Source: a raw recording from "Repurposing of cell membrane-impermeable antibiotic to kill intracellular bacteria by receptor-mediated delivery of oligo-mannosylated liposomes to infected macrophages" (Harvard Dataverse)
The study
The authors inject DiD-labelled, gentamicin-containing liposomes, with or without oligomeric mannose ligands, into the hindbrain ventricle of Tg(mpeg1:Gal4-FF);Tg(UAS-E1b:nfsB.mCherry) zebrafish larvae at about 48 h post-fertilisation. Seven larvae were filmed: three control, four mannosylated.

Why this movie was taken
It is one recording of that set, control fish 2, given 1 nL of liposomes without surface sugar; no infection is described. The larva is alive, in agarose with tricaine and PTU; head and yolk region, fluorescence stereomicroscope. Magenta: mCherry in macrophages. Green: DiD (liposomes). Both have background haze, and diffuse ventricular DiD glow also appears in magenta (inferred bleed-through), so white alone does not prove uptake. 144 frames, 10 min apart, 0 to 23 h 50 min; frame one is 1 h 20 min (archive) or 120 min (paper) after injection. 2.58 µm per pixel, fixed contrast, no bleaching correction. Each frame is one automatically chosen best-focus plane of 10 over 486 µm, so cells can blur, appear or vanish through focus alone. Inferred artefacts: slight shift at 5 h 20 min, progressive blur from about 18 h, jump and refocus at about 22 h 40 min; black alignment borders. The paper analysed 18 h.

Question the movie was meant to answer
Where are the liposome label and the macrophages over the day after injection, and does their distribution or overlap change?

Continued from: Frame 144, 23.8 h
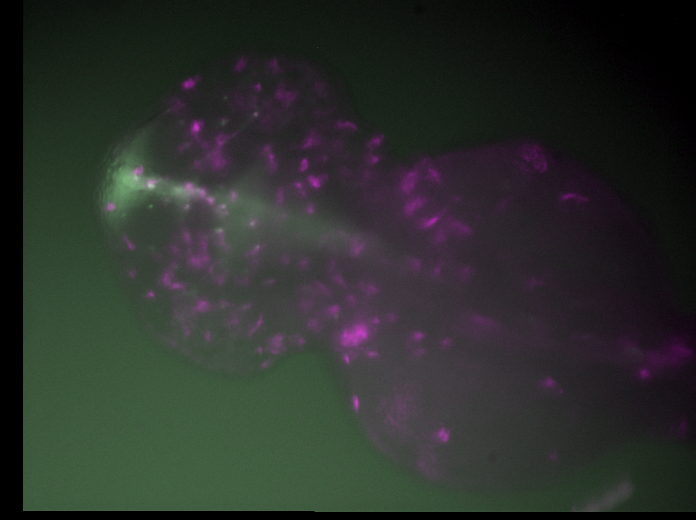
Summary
The brain ventricles hold most of the injected liposomes while macrophages patrol around and probably within them. At 0.0 h, DiD already fills the connected hindbrain, midbrain and forebrain ventricles, and a few compact hindbrain bodies carry both signals. Macrophages move from the front of the yolk to the hindbrain margin by 1.3-2.2 h, but that row breaks up from 3.0 h. One macrophage crosses the whole midbrain, nearly 0.3 mm in 4.5 h. The double-signal bodies, probably DiD-carrying macrophages partly mixed with aggregates, repeatedly separate and regroup: compact at 1.7-3.8 h, beaded at 5.5 h, compact at 10.0-12.0 h, loose by 14.0-15.0 h and briefly compact again at 16.8-17.3 h. One travels along the front wall to the lateral recess by 7.0 h, with mCherry about twice what bleed-through explains; another runs tailward through the hindbrain's taper at 19.3-20.5 h. From about 18 h, defocus hides most of the head. After refocusing at 22.7-22.8 h, many macrophages occupy the head, and small mCherry-rich bodies line the midline beside DiD puncta.

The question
The movie answers partly. Liposome label stays mainly in the ventricles, with persistent puncta in the tectal branches and behind the hindbrain, but its balance shifts. Hindbrain DiD falls steadily, to about 70% at 4.7 h, 44% at 12.0 h and 20% at 23.8 h, while forebrain DiD first rises about 40% by 8-9 h and ends near 80%. Uniform bleaching cannot produce opposite changes, but the movie does not separate redistribution, outflow, bleaching and uptake. Total ventricular DiD also falls, to about a third, in two other control larvae. Overlap changes from a few intense hindbrain bodies (0.0 h), through a beaded line (5.5 h) and compact mass (12.0 h), to small, offset midline contacts (22.8-23.8 h). From 5.5 h, many of these bodies carry mCherry above bleed-through, so macrophages do associate with label; internalisation remains unproven. Macrophages look more evident throughout the head at the end, partly through refocusing. The 21.5 h frame is too blurred for head comparisons, and one fish cannot test mannose.

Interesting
1. The double-signal bodies cluster and separate repeatedly (1.7-17.3 h). Macrophages may adhere transiently around shared material, possibly exchanging it. I am moderately confident of the cycling, less so of its cause. Fast confocal stacks with membrane and phagosome markers could separate cell contact from focus and aggregation.

2. Forebrain DiD rises while hindbrain DiD falls (0-9 h), and outlasts it to 23.8 h. Bulk transfer from hindbrain to forebrain is not the obvious cause: in other larvae of this age, fluid moves from the diencephalic to the telencephalic ventricle but hardly from hindbrain to diencephalon (PMC4915066). Label shifting within the forebrain and midbrain, liposomes sticking to the epithelium or ventricle reshaping are alternatives. Confidence is high that the loss is uneven, low on why. Full-depth imaging with an inert co-injected tracer, photobleaching recovery and cilia-deficient larvae would test this.

3. Macrophages gather repeatedly at one side of the head-yolk junction (13.5-14.0 h, tighter at 23.3-23.8 h) with little evident DiD. A local trigger such as dying cells or mounting stress might attract them, or patrol routes might simply meet there. I am fairly sure of the grouping, unsure of the trigger. Uninjected and vehicle-injected larvae, with death and neutrophil reporters, could distinguish these.

